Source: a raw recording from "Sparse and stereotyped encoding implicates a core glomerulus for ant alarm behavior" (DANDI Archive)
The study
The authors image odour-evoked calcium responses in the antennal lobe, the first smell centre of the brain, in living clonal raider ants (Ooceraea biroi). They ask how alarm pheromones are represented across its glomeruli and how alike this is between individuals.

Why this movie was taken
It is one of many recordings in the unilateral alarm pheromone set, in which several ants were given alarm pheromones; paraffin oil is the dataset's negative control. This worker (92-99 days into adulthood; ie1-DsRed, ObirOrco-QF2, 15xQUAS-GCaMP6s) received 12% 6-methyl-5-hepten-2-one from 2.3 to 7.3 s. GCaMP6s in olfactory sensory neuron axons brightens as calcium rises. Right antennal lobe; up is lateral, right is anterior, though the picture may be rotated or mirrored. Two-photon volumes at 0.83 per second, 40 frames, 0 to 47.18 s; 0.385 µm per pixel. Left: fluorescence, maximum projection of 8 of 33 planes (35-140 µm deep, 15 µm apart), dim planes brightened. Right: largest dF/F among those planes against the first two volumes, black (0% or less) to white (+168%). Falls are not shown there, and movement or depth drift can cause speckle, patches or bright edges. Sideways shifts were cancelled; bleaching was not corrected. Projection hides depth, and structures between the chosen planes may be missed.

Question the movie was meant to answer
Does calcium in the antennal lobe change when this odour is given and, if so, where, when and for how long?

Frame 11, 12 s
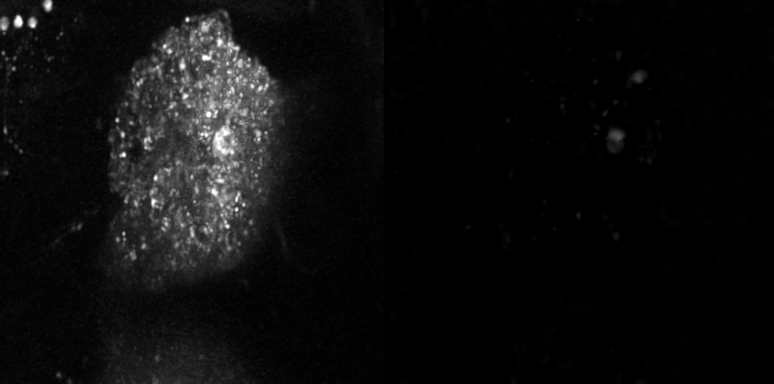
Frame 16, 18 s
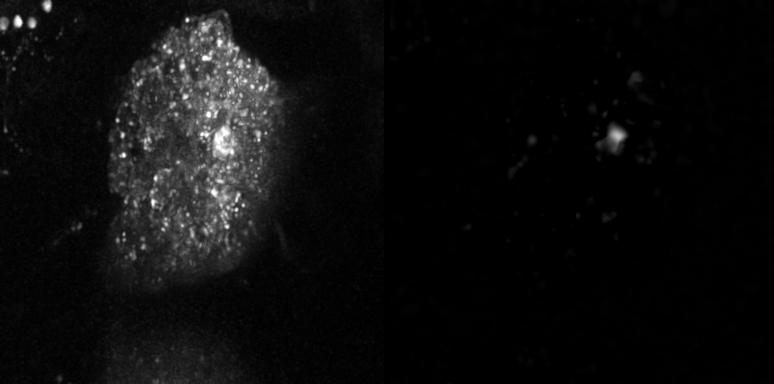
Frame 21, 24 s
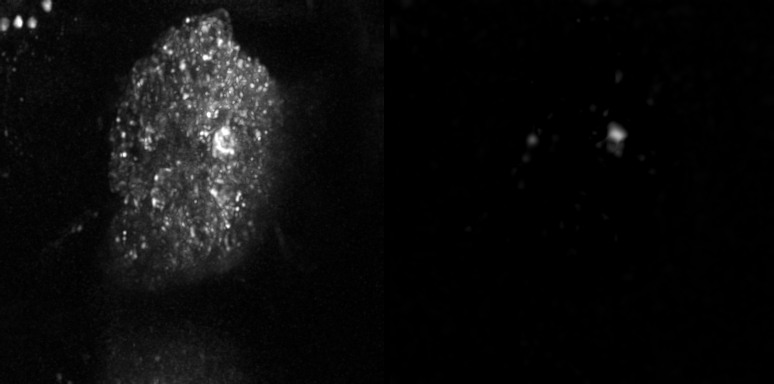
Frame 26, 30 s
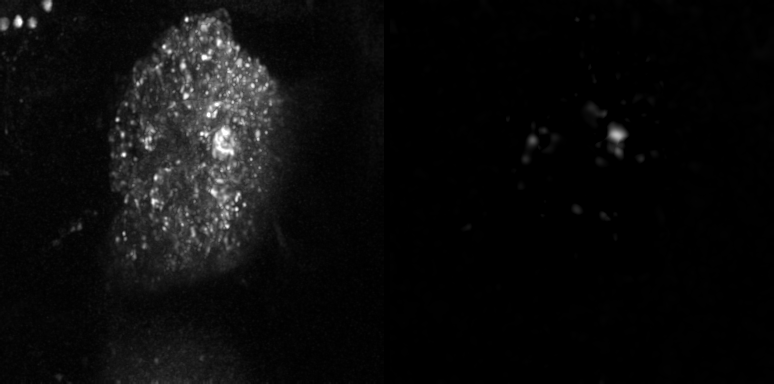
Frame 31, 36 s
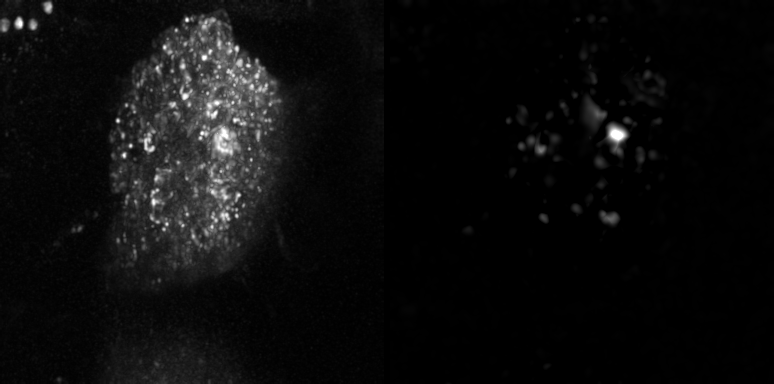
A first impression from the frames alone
Sensory axons ramp slowly after the odour ends, then stay high with no decay. The frames show the ring outshining its neighbours from about 7 to 8 s, climbing to about 18 s, staying level to about 30 s and never recovering by 47 s, after a pulse that ended at 7.3 s. GCaMP6s decays within seconds once calcium falls, so a real signal needs continuing calcium entry. My notes report the same lasting rise in a second trial of this ant with this ketone, and a decaying response to another odour, which makes a fixed failure of calcium clearance less likely. Possible causes are ketone retained in the sensilla or tubing, after-firing of one receptor type, or prolonged calcium entry at the terminals. Depth drift adds to the signal, mainly after 31 s, and cannot be removed here.

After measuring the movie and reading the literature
Smell-nerve endings stay bright after alarm odour ends
In a clonal raider ant given a 5-second puff of an alarm ketone, one cluster of smell-nerve endings brightened late, kept rising for about 15 seconds after the puff and was still brighter than its surroundings 40 seconds later, but the last part of this recording is affected by tissue drift and it is not known whether the odour itself lingered.

Alarm odours should come and go quickly, so how long sensory input lasts matters. Tests that would settle this finding could not be run: there was no paraffin-oil movie, no odour measurement at the antenna, no depth registration and no second pulse.

In this recording a ring-shaped glomerulus made of sensory axon endings responds slowly to 5 s of 6-methyl-5-hepten-2-one. Against its surround it is unchanged during most of the pulse (0.96), rises at 7-8 s (1.11), reaches half its peak at 12 s and peaks near 22 s (about 1.5), some 15 s after the pulse. It holds to 30 s, where none of 400 random regions matches it. That much of the first description is right.

The end of the movie is weaker. Uncorrected brightness is back to 1.02 of baseline, only 8% of the peak rise; the ring is still high only relative to a lobe that dims throughout (87% kept against the surround, 77% against the lobe). The dF/F step at 31-36 s has no counterpart in the ratio and comes with a change of texture, so it is depth drift acting through a maximum projection.

The second trial of this ant with the same ketone is better: the same spot more than doubles, with the same half-rise, and keeps 86-92% to the end by every measure. A second ant keeps 82-87%. In a third ant the ring fails: it keeps 36-42% and is not distinct from random regions at the end, although another cluster there is long-lasting but declining. Ring persistence is therefore counted in 3 of 4 ketone movies and 2 of 3 ants.

With 4-methyl-3-hexanol a neighbouring glomerulus peaks at 11 s and decays, while the ring does not respond and dims. So the rig can give a decaying response for another compound, but the ring's own ability to clear calcium is untested, contrary to the first reader's argument.

The cause is inferred, not seen. I favour ketone lingering at the receptors; prolonged receptor firing and calcium release within terminals remain open.

The source paper could not be opened. The group's follow-up takes its peak at frames 9-14 and sums to frame 40, so late, long traces are expected. The nearest opened result is in flies, where 5 s odours give 40-90 s calcium responses in sensory terminals, partly from internal stores. What is left as new is an ant example with this ketone, which the source may already show.

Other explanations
Cause, given a real response (shares with the 55% above sum to about 100%):
(1) Prolonged receptor activation or after-firing of sensory neurons, about 25%. For: fly Or42b neurons fire for minutes after 0.5 s of certain odorants, receptor-specific. Against: that case is a fast peak then a tail, not a slow ramp. Untested here.
(2) Store-dependent calcium release or slow clearance in the terminals, about 20%. For: fly sensory terminals show a delayed store-dependent component with responses of about 40-90 s after 5 s of odour. The first reader's argument against failed clearance is weak: the decaying response was in a different glomerulus and the ring did not respond to that odour. Untested here.
Instead of a real response:
(3) Depth drift and dimming as the whole explanation, about 5% for 7-30 s, about 35% for the level after 31 s in the main movie. For: absolute brightness returns to baseline and texture changes. Against: repeat at the same position with stable texture and 86% kept uncorrected.
(4) Spontaneous or airflow-evoked activity, or carry-over from an earlier trial, about 5%. Against: same 12.1 s half-rise in two trials; no ring response to 4-methyl-3-hexanol given through the same airflow. No paraffin-oil movie to close it.

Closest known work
Nearest: PMC3226658 (opened): fly sensory axon terminals, 5 s odour, delayed store-dependent calcium component, first responses about 67, 40 and 90 s for three odours. Same: compartment, pulse length, tens of seconds, odour-dependent. Differs: fly, bioluminescence, other odours.
PMC11265976 (opened): same species, indicator, method, pulse; late peak window; 3-hexanone responses in PGb decline more slowly in old than young ants. Differs: other odours; no near-constant response in the passages read.
PMC4735300 (opened): fly Or42b neurons fire for minutes after 0.5 s of certain odorants; other strong activators end in 2-6 s. Differs: spikes, immediate onset.
PMC5960692 (opened): prolonged class of fly ORN axon calcium responses, pulses checked with a PID; most glomeruli back to baseline within 20 s.
PMC3145592 (opened): why odour adsorption must be checked by PID; no ant data.
PMC13066794 (search abstract only): post-odour activity in locust and mouse.
Left as new: only the ant example with this ketone, as far as the open literature could show; the source paper may already plot it.

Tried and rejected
Right-panel dF/F alone: rejected because it clips, takes the maximum over planes and jumps with drift after 31 s. Automatic peak picking chose the wrong spots in rec_15999789 and rec_16002066; my first ring position in rec_16002066 was wrong and was corrected. Lateral drift tested and small. ROI radii 9, 12 and 15 px give the same shape. Three normalisations compared: they disagree at the end of the main movie (87%, 77%, 8% kept) but agree in rec_15999954 and rec_15994245. PROCESSING: 8 of 33 planes were projected by maximum, so another depth can replace the ring's plane; this could produce the late dF/F step and part of the late level, but is unlikely to give the repeated 7-30 s rise. No frame averaging was stated. Display gamma was inverted, but per-plane brightening and maximum projection cannot be undone, so ratios are not true dF/F. The match of rings between ants is by position and shape only.

